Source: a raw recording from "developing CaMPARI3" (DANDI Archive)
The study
CaMPARI is a fluorescent calcium sensor that violet light converts permanently from green to red while calcium is high. Its fluorescence also dims reversibly on binding calcium. To develop CaMPARI3, CaMPARI1 and candidate variants were expressed in mice with viral vectors and compared by two-photon imaging of the living visual cortex.

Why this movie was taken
It is one of many recordings testing variants. Living mouse phpV12-2 (P60) expresses CaMPARI1 variant 12 after retro-orbital injection of a PHP.N-capsid virus. Two-photon excitation 950 nm, 100 µm deep by the recording's name, during visual stimulation (type and timing not stored). Left: fluorescence (calcium rise = darker). Right: same area, fall below each pixel's 85th percentile in this clip, in noise units from 1 (black) to 17 (white), so calcium rise = brighter; faint flickering mottle is noise. The clip is 59.6 s, 150 frames, 0.4 s each (12 raw frames averaged); smoothed in time and space, more heavily on the right. Fixed contrast; no motion or bleaching correction stated. Movement, bleaching, stray light or vessel shadows can also show. It is a 172x172 px crop of a 512x512 field, placed using the authors' traces, so not a random sample. Scale not recorded; view may be rotated or mirrored.

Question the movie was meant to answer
Does the sensor's fluorescence change during the recording, and if so where, when and in which direction?

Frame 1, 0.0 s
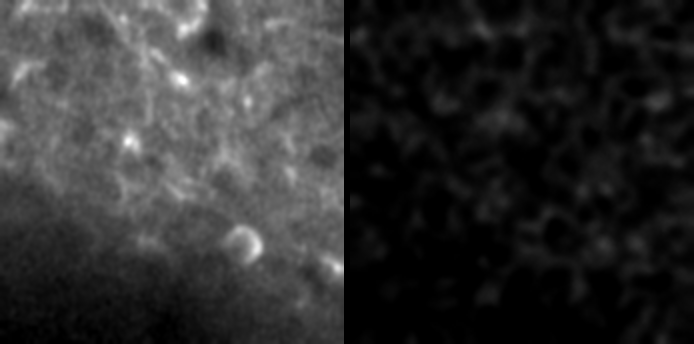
Neurons in the visual cortex of a living mouse are carrying CaMPARI1 variant 12, and at this moment they give no clear sign of a calcium rise. About 100 µm down, probably near the layer 1 to layer 2 border, the sensor fills a dense felt of dendrites and axons (neuropil), with a few brighter processes running through it. One strongly expressing cell shows a bright crescent of cytoplasm around a dim centre, as expected if the sensor is kept out of the nucleus; CaMPARI was built with a nuclear export signal. Dim round gaps in the neuropil are probably weakly labelled cell bodies or their nuclei. The deep shade along one side may be a vessel overhead blocking light, so silence there would mean little.

When a neuron fires, voltage-gated channels admit calcium, calmodulin in the sensor binds it and grips its partner peptide, and the green fluorophore dims. Pumps and buffers then clear the calcium and brightness returns. Violet light during high calcium would make a permanent red form, but none is stated here, so the test is the reversible dimming during visual stimulation. The fall map now holds only faint, scattered mottle near the noise floor, including around the ring-shaped cell, which looks to be at or near rest.

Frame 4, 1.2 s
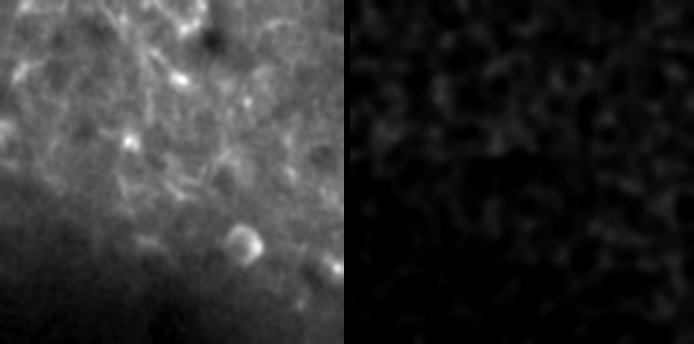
The neurons and neuropil stay at or near resting calcium over these 1.2 s, as far as this sensor can show. The fall map holds only weak mottle that rearranges from moment to moment, and no patch strengthens into the shape of a cell body or dendrite. The strongly expressing ring-shaped cell keeps its bright cytoplasm, so it gives no sign of the calcium-bound, dim state.

This does not prove that every cell is silent. One or two action potentials admit little calcium, and a sensor that dims only slightly could miss them after the averaging and smoothing. The stimulus timing is also unknown, so this may simply be a gap between stimuli. The ring cell's rim looks slightly more complete, but it brightens by only 1 to 2% and the cell does not shift sideways, so photon noise, which is less well averaged in the very first frame, explains this at least as well as movement or calcium.

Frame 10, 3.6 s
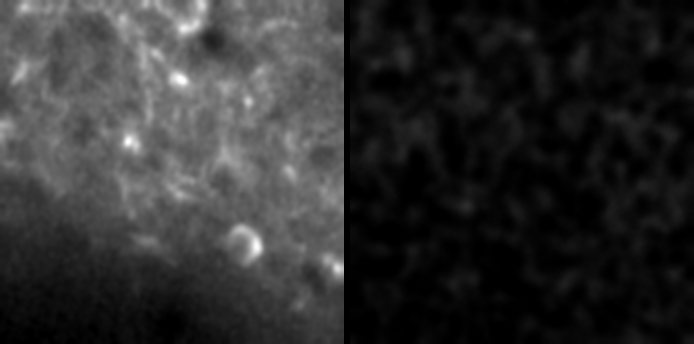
The neurons still show no convincing calcium rise by 3.6 s, so the quiet state now covers the whole opening of the recording. The neuropil and the brightly labelled processes hold their fluorescence to within 1 or 2%. The weak patches in the fall map stay near the noise floor, and none fills out a cell body. A few linger for about a second, but smoothing over time would stretch noise that way too, so they are not good evidence of dendritic activity.

The ring-shaped cell's cytoplasm again looks like an open crescent, but it is no dimmer than at 1.2 s, and the fall map shows nothing there. A calcium rise would be expected to dim the sensor throughout the cytoplasm, so the changing look of the rim is most simply noise; the cell keeps its place, although a slight move along the optical axis cannot be excluded. A strong burst would probably have lasted several frames here, whereas isolated spikes could still go unseen.

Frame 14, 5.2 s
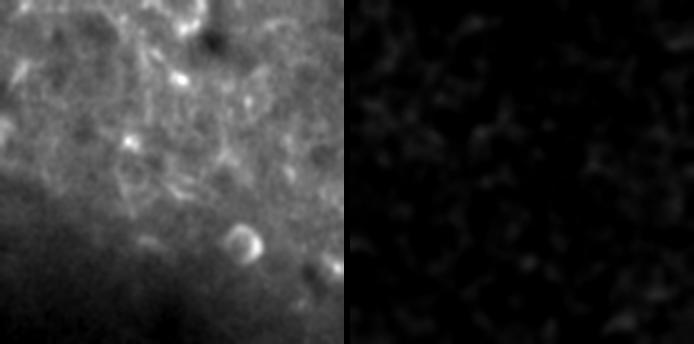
The neuropil moves slightly away from a calcium-rise signal: its fluorescence climbs by a little over 1% between 3.6 and 5.2 s, and the fall map's faint mottle thins across most of the field. A broad drop in background calcium, as synaptic input to many dendrites and axons eases, could do this. So could a small shared change in brightness or focus, and one such step cannot tell them apart.

Movement is possible but not shown. A small dark spot in the neuropil sharpens near 4.8 s, as a slightly different optical plane would allow, yet no outline shifts sideways and the rise is spread over the whole lit field. The strongly labelled curved band at the edge of the view, beside the larger dark spot, brightens more than its surroundings, by several percent, which could be less calcium in that structure or a slight focus change.

One weak branched patch in the neuropil lasts from 4.4 s and is fading by 5.2 s; it stays near the noise floor, too faint to call dendritic activity. No cell body shows a convincing calcium rise.

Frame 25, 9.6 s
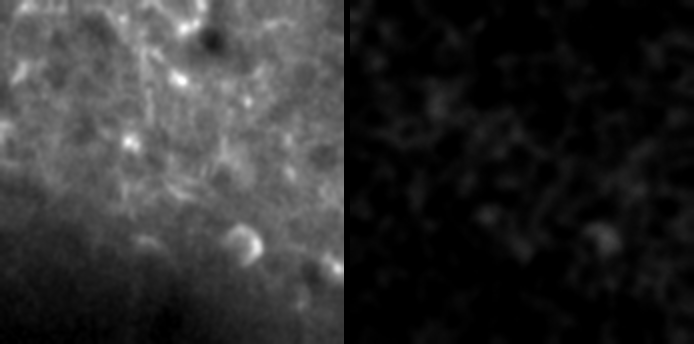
The strongly expressing ring-shaped cell now gives the first credible sign of a calcium rise. A fall signal fills in over its cytoplasm by 8.8 s and widens into a crescent by 9.6 s, matching the thicker side of its rim, as the cytoplasm loses about 4% of its fluorescence. At 8.0 s there was only a speck there, no stronger than the surrounding mottle. Calcium entering during a run of spikes, probably through voltage-gated channels, would bind the sensor and dim it in this pattern, leaving the sensor-poor nucleus out. The slow growth may reflect continued firing, but smoothing in time also blurs the onset.

The cell does not slide sideways while it dims, and the neuropil falls by less than 1%, so a sideways movement or a shared loss of light is a poor explanation. A small move along the optical axis could still contribute, but other bright processes show no matching fall. The neuropil's mottle has returned but remains weak, so any wider activity is unproven.

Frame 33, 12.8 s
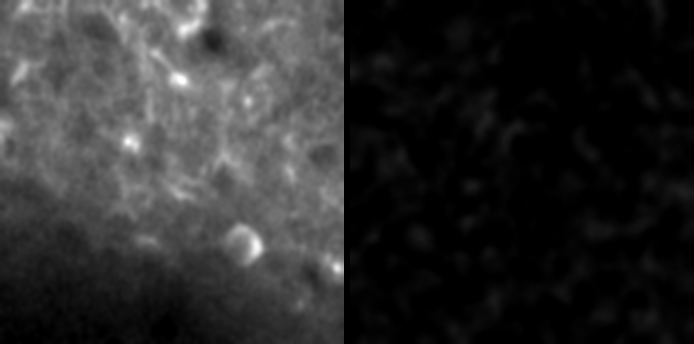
The ring-shaped cell appears to complete a reversible calcium event and return to rest. Its fall signal persists through 11.2 s, weakens from about 11.6 s and is lost in the mottle by 12.4 s, so the dimming lasted roughly 4 s. A run of spikes that stopped would do this: pumps and exchangers probably clear the calcium, it leaves calmodulin, and the sensor regains its bright state. Recovery also argues against bleaching. In comparable CaMPARI recordings of mouse visual cortex each drifting grating lasted 4 s [PMC9871923], so one stimulus could have driven it, though that is a guess while this movie's timing is missing.

At 10.8 s the signal rounds out over the cell's centre, so the earlier reading that the nucleus was spared was too firm; smoothing or cytoplasm above and below the nucleus could fill it in.

The neuropil brightens by less than 1% as the cell recovers by about 4%, so a shared change explains only a small part. One weak event is not proof, and no other cell body shows a comparable response.

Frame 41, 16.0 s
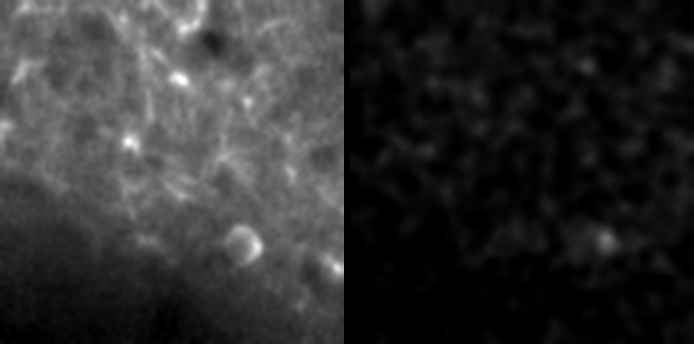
The strongly expressing ring-shaped cell begins a second apparent calcium rise, after about two quiet seconds. A speck appears on the thick side of its cytoplasm at 14.8 s, is clear by 15.6 s and stronger at 16.0 s, with a weaker haze over the rest of the cell. Renewed spiking that admits calcium would do this. The signal should peak where sensor-filled cytoplasm is thickest, so its one-sidedness need not mean calcium enters only there.

The neuropil dims with it, by about 1.5% by 16.0 s, and its mottle rises across much of the field. Many dendrites and axons receiving input together would cause this; grating-driven neuropil signals in mouse visual cortex are broad and more reliable than those of single cell bodies [PMC5519560]. A shared brightness change could too. The cell falls about 5%, more than other bright processes, which favours a change of its own.

This onset follows the first by about 8 s, the length of one cycle when a 4 s grating alternates with 4 s of grey, as in comparable recordings [PMC9871923]. That hints at a stimulus, but two onsets cannot prove it.

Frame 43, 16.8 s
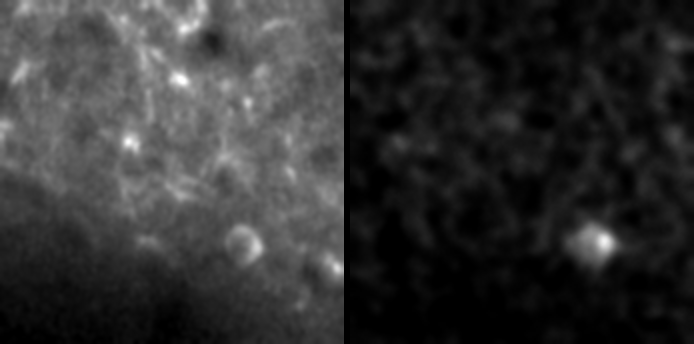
The ring-shaped cell now undergoes the strongest calcium rise so far, most likely because it is firing a sustained burst. Its fall signal spreads from the thick-side spot over most of the cell body by 16.4 s, then climbs steeply by 16.8 s to well above the neuropil mottle and the first event. The cytoplasm itself is visibly dimmer, by about 11%, while its outline stays in place. That is what calcium binding throughout the cell should do, and a sideways shift should not.

Calcium entering with each spike probably arrives faster than pumps can clear it, so the sensor dims further with each frame; smoothing in time stretches this climb.

The neuropil also reaches its deepest dimming so far at 16.8 s, about 2.5% below its level at 14 s, and the other bright processes fall by about as little. Synaptic input shared by many processes, perhaps driven by a stimulus that also excites the cell, could produce both; a shared brightness or focus change could add to the small part but cannot account for the cell's much larger fall. Faint streaks above the cell could be its dendrites, but they barely exceed the noise.

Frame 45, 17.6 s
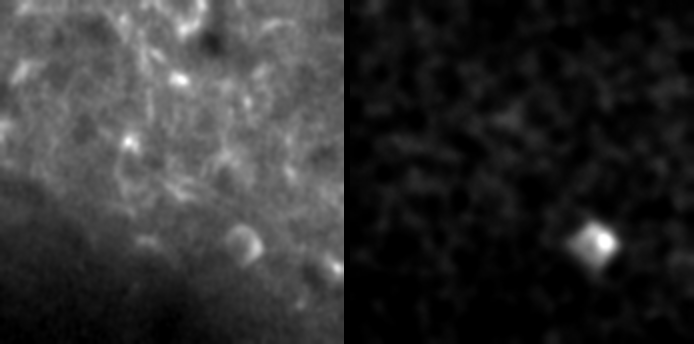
The ring-shaped cell holds calcium high, with entry probably now close to balanced by removal. Its fall signal climbs again by 17.2 s, then changes little by 17.6 s while the cytoplasm stays about 13% dim. Continued spiking could sustain this, although slow calcium release from the sensor and smoothing in time would also prolong it. The thick side has reached the top of the display scale, so a further rise there would be hidden in the fall map.

The upper edge is now stronger than the cell's centre, hinting at the cytoplasmic ring around a sensor-poor nucleus, though smoothing makes this tentative.

Meanwhile the neuropil is already recovering: its mottle thins and it regains nearly 1% by 17.6 s. A brief onset response shared by many fine processes could fade this way while the cell body stays loaded with calcium, but a shared brightness or focus change would look similar. Either way the cell's response outlasts it. The faint streaks above the cell fade as its body stays active, which weakens the suggestion that they were its dendrites.

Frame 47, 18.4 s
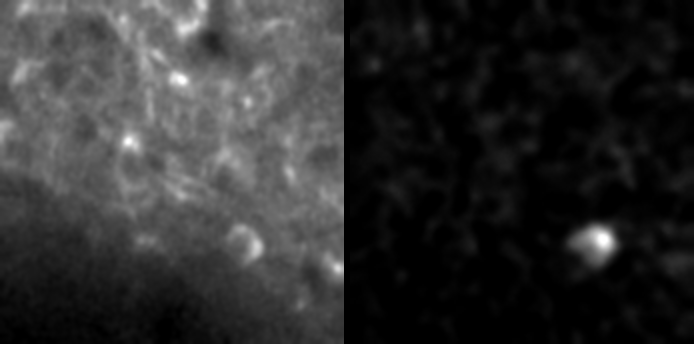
The ring-shaped cell keeps its calcium high, with at most a slight easing. Its fall signal shrinks a little at 18.0 s and stays reduced at 18.4 s: the strongest core on the thick side narrows, and the side opposite it drops away, leaving a notched crescent. Slower spiking would let pumps and exchangers overtake entry, so some sensor would lose calcium and brighten. The change is small, though. The cytoplasm regains only about 1.5% of its fluorescence, roughly half of it shared with the neuropil, so noise or a shared brightness change is just as likely as a lull in firing.

The notch lies where the cytoplasmic rim is thin or open, so calcium need not fall there first; with little sensor, that side would sink toward the noise sooner.

The neuropil's mottle keeps thinning while the cell stays strongly dimmed, again separating its response from shared fluctuations. A faint streak farther above the cell stays near the noise and does not visibly join it, so it is not evidence of a responding dendrite.

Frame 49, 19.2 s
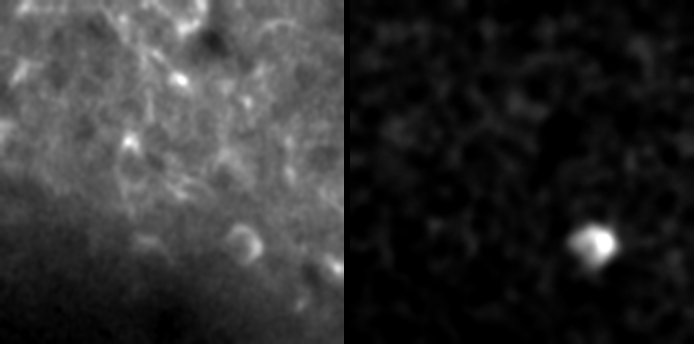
The ring-shaped cell reaches its deepest dimming yet, about 14% below its level before the event, so calcium entry still matches or exceeds removal. Its fall signal turns upward by 18.8 s as the saturated core on the thick side widens. By 19.2 s the core runs down much of that side and the notch has partly filled.

A second volley of spikes on top of calcium not yet pumped out would do this, as happens when bursts follow closely. Steady firing would do it too, with calcium slowly building on the sensor, because the dip at 18.4 s was little larger than the cell's ordinary fluctuations. The core is clipped at the top of the display, so its widening is a better guide to the increase than its brightness.

The neuropil dims by only about 0.5% over the same time, mostly far from the cell, so a shared dimming cannot explain the whole further fall. The faint streak above breaks up while the cell body strengthens, further evidence against its being the cell's dendrite.

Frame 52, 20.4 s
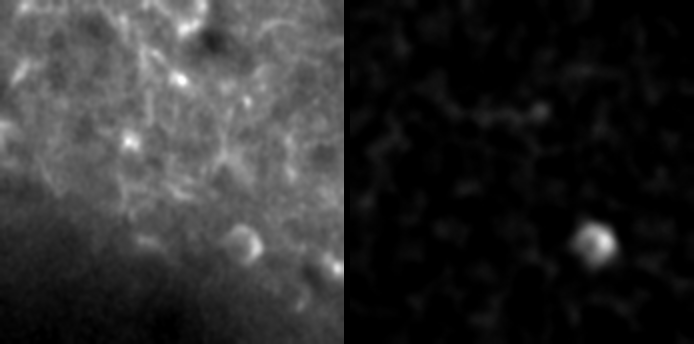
The ring-shaped cell now clears calcium faster than it enters, most likely because its firing has slowed or stopped. Its fall signal barely changes at 19.6 s, then weakens over the whole cell body by 20.0 s and again by 20.4 s, when even the thick side is no longer clipped. This turn comes 4 to 5 s after the rise began, about what a 4 s stimulus would give [PMC9871923], though no stimulus record confirms it. The signal remains far above the neuropil, so much of the sensor is probably still calcium-bound.

As it weakens, the signal resolves into a cytoplasmic ring around a dimmer centre, strengthening the case for a sensor-poor nucleus. The neuropil brightens by about 1%, so a shared change adds slightly to the apparent recovery.

A small neuropil spot stays in place from 19.6 s, with a faint streak beside it by 20.4 s. It dims by about 5% at 20.0 s, more than any other patch of its size in the field, so local calcium in a dendrite or axon is a fair guess. It is not visibly connected to the cell.

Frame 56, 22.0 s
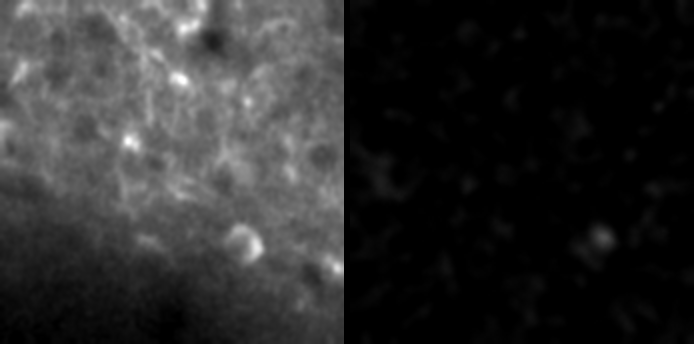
The ring-shaped cell clears most of its calcium, with no sign of renewed firing. Its fall signal drops quickly to about 21.2 s, then more slowly, leaving a weak spot on the thick side by 22.0 s while the cytoplasm regains brightness within the same outline. Half of the lost fluorescence is back within about 2 s of the deepest dimming, and about 70% by 22.0 s. This slowing decline is expected when pumps and exchangers remove calcium in proportion to what remains, although slow release from the sensor and smoothing in time could also shape it; CaMPARI1, the parent sensor, unbinds calcium slowly [PMC6202339]. Recovery after the strongest dimming shows that most of this change was reversible, so bleaching or permanent conversion cannot explain it.

The last signal sits where sensor-filled cytoplasm is thickest and a small fall is easiest to detect, so calcium need not linger there.

The neuropil's mottle also thins, so a small shared brightening may contribute. The spot and streak seen at 20.4 s fade by 21.2 s; a local dendritic or axonal rise could be that brief, but so could a fluctuation.

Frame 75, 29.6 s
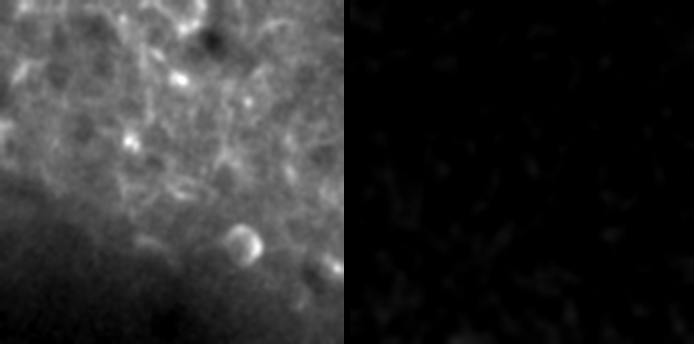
The ring-shaped cell's recovery pauses and then finishes, and it stays at rest. About 80% of its lost fluorescence is back by 23.2 s, when a weak fall signal still marks the thick side of its cytoplasm. It then stops brightening until about 25.6 s, and completes its recovery by 28.0 s. At 29.6 s the cytoplasm is bright and only a speck no stronger than the mottle remains. Most of the sensor has therefore released its calcium, although single spikes could still go unseen.

The pause goes with a fall of about 1.5% across the neuropil from 23.2 to 24.8 s, which returns by 28 s. The cell does not dim beyond the neuropil, so the haze over it at 24.4 to 25.6 s is not good evidence of renewed firing. The neuropil fall comes about 8 s after the previous one, so shared synaptic input to a repeating stimulus could drive it, but a shared brightness or focus change remains possible. A neuropil spot at 27.2 s is gone by 28.4 s.

By 28.4 to 29.6 s the whole field is about as quiet as it has been. Neurons and neuropil sit near their bright level, which argues against much bleaching so far.

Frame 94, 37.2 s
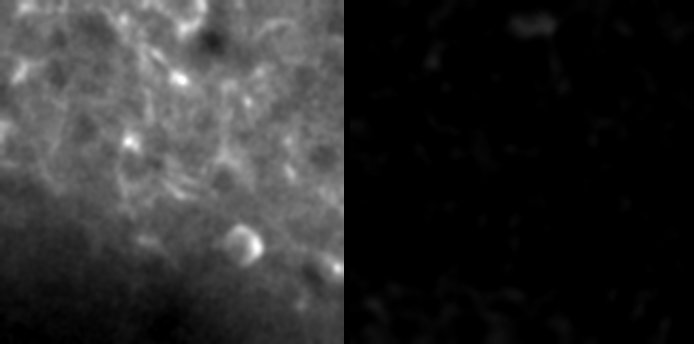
The ring-shaped cell stays near rest, while another structure may be starting a calcium rise. This is the strongly labelled curved band at the edge of the view, beside the dark spot. It could be the cytoplasmic rim of a second cell body, so counting it among the bright processes may have been wrong. A faint fall signal shows there from about 35.6 s and is stronger by 37.2 s, lying along the lower part of the curve, where the band has dimmed by about 3%. Spikes admitting calcium would dim the sensor this way. The band keeps its place, but a small focus shift at such a bright edge could mimic so slight a fall.

The neuropil dims by a little over 1% to about 32.4 s and has recovered by 33.6 to 34.4 s, again about 8 s after its previous fall. A repeating stimulus could pace such shared input. The ring cell dims only about 1% more than the neuropil, so it gives no clear response of its own. By 37.2 s most of the neuropil is quiet, which makes the patch on the band more local. A faint streak beside it is too weak to call a dendrite.

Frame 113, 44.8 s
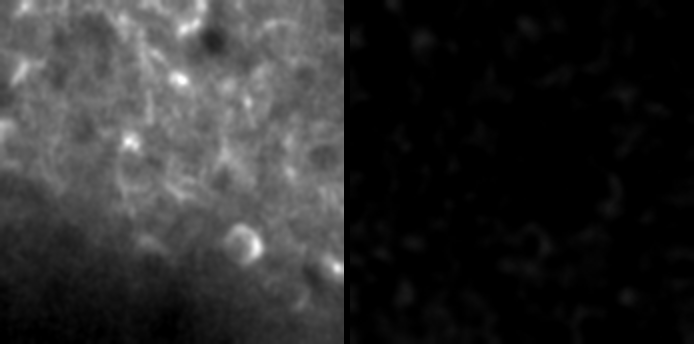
The curved band holds its possible calcium signal until about 40.0 s and then loses it. The fall signal strengthens to 38.0 s, shrinks to a compact spot on the lower curve that is just as strong at 39.6 s, and no longer stands out by 40.8 s. The band dims there by 3 to 4% and recovers, more than similar patches of neuropil do, over about 5 s. Spikes followed by calcium removal could do this. But the same band brightened by as much near 4.4 s and drifted back only by about 14 s, so its brightness wanders for other reasons too, and the event stays unproven. A speck there at 44.8 s is no stronger than the mottle.

The ring-shaped cell shows a brief dimming of its own at 40.4 to 41.2 s. Its cytoplasm falls about 3% more than the neuropil, and the brightest patch in the fall map at 40.8 s lies on it. A few spikes could do this, much fewer than in the strong event. The neuropil dims by about 1% at the same time, close to the 8 s rhythm of its earlier falls, so a weak stimulus response is possible. A faint haze at 43.6 s rises with the neuropil and is weaker evidence.

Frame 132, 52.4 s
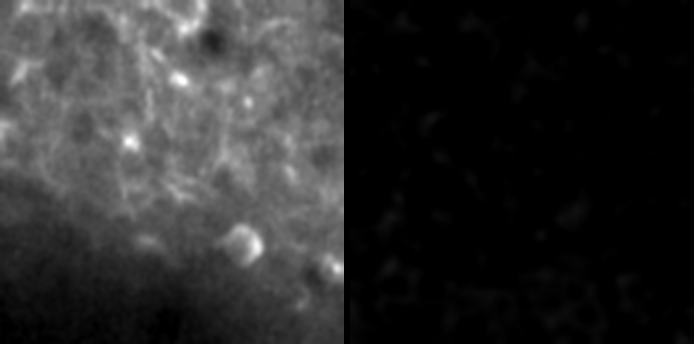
The neurons and neuropil stay near resting calcium, and the ring-shaped cell shows no new burst. Weak patches lie on and around it at 46.0 s, but they are no stronger than the mottle nearby and are gone by 47.2 s. Its cytoplasm stays bright, so about 30 s have passed since its strong event without a comparable one. If stimuli continued, it may respond only to some of them, as selective visual cortical neurons do; its firing could also be unrelated to them.

The curved band gains a faint mark along its lower edge at 48.8 s, lost by 50.0 s, which is too weak and brief to support a calcium rise.

At 50.0 s the fall map is almost empty, so most sensor is near its brightest level late in the recording, leaving little room for cumulative bleaching. Mottle returns by 51.2 s and by 52.4 s is densest in the shaded region, where low light probably makes small falls unreliable.

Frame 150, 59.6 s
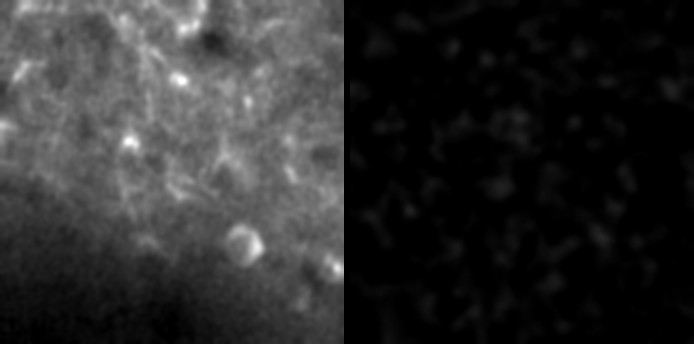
The ring-shaped cell ends the recording without a convincing new burst. Its cytoplasm reaches its brightest of the minute near 54.8 s, as calcium-free sensor would, then slides down by about 5% to the end, most of it a return to its usual level. A speck on its thick side at 58.4 s becomes a weak patch by 59.6 s. A few spikes could do this, but the neuropil's mottle rises across the whole field at the same moment and is about as strong. Shared input, a focus change or less effective smoothing at the end of the clip could explain both. A similar rise at 56.0 to 57.2 s largely faded by 58.4 s, with no clear response in the cell.

Across the minute, this cell gives the only strong evidence of sensor function: a weak dimming from about 8 to 12 s, then a much larger one from about 15 to 23 s that reversed, as calcium binding and release would do. The field ends about 2% brighter than it began, so net bleaching is not visible. The neuropil's faint dips recur about every 8 s and the cell's two events start about 8 s apart, which suits a repeating visual stimulus, but without its timing the burst cannot be called a visual response.

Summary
Calcium entering a firing neuron binds calmodulin in CaMPARI1 variant 12 and dims its fluorescence; pumps and exchangers then clear the calcium, and the sensor brightens. The sensor fills a dense neuropil and one strongly expressing, ring-shaped cell.

That cell gives no convincing signal until 8.8 s, then dims by about 4% and recovers by about 12.4 s. A second rise begins near 14.8 s, climbs steeply by 16.8 s, and is deepest at 19.2 to 19.6 s, when the cytoplasm is about 15% dimmer than after full recovery. It fades from 20.0 s, is half recovered near 21 s, pauses from 23.2 to 25.6 s and is complete by 28.0 s. A run of spikes lasting 4 to 5 s probably drove this, though spikes were not recorded; a small dip at 18.4 s is too slight to show two volleys. A brief dimming of about 3% at 40.8 s may be a third, weak event.

The neuropil dims by only 1 to 2.5% at a time, most strongly at 16.8 s as the cell's burst begins. These falls recur roughly every 8 s. A curved band at the edge dims by 3 to 4% from about 35.6 to 40.0 s, which is unproven as calcium because its brightness also wanders at other times.

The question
Yes for one cell. Fluorescence clearly changes in the ring-shaped cell, and the direction is downward, followed by recovery. Frames from 16.4 to 20.4 s show it best: the cytoplasm dims within an outline that does not move while the neuropil changes by a few percent at most. The bright cell at 29.6 s shows reversal, which argues against bleaching or permanent conversion, and the field as a whole ends about 2% brighter than it began. The event at 8 to 12 s is weak but exceeds the fluctuations of comparable patches elsewhere in the field.

The movie does not show that the stimulus caused either event, because its timing is missing. It also cannot give the variant's sensitivity without spike recordings, or the fraction of responding cells, because the crop was chosen using the authors' traces.

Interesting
1. The activity may follow a hidden stimulus cycle. The cell's two events start about 8 s apart, and the neuropil dips begin near 15, 23, 31, 39, 47 and 55 s, with a few dips off the beat. A comparable study showed 4 s gratings separated by 4 s of grey, in eight directions repeated five times [PMC9871923]; 40 such cycles take 320 s, and this recording lasts about 321 s at 30 frames a second. Other recordings of this dataset show a rhythm near 8 s as well. I am fairly confident of the rhythm and less so of its cause: in one recording the swing looks closer to a square wave, so stray monitor light may contribute. The stimulus log would settle it.

2. If that cycle is right, the cell responded strongly in one presentation, weakly in the one before, and little in most others, as a direction-selective neuron would. Spontaneous bursting could look the same. Averaging all five repeats of each direction would test it.

3. The cell body dims by about 15% while the neuropil falls by 1 to 2.5%. In mouse visual cortex the neuropil responds to gratings broadly and more reliably than single cell bodies [PMC5519560], so small shared dips beside one selective cell would make sense. Brightness or focus changes could also make such dips. A calcium-insensitive reference protein would separate them.

4. The curved band may be a second cell that responded weakly, and a small neuropil spot dimmed by about 5% near 20 s. My confidence in both is low. A depth stack would show what these structures are.

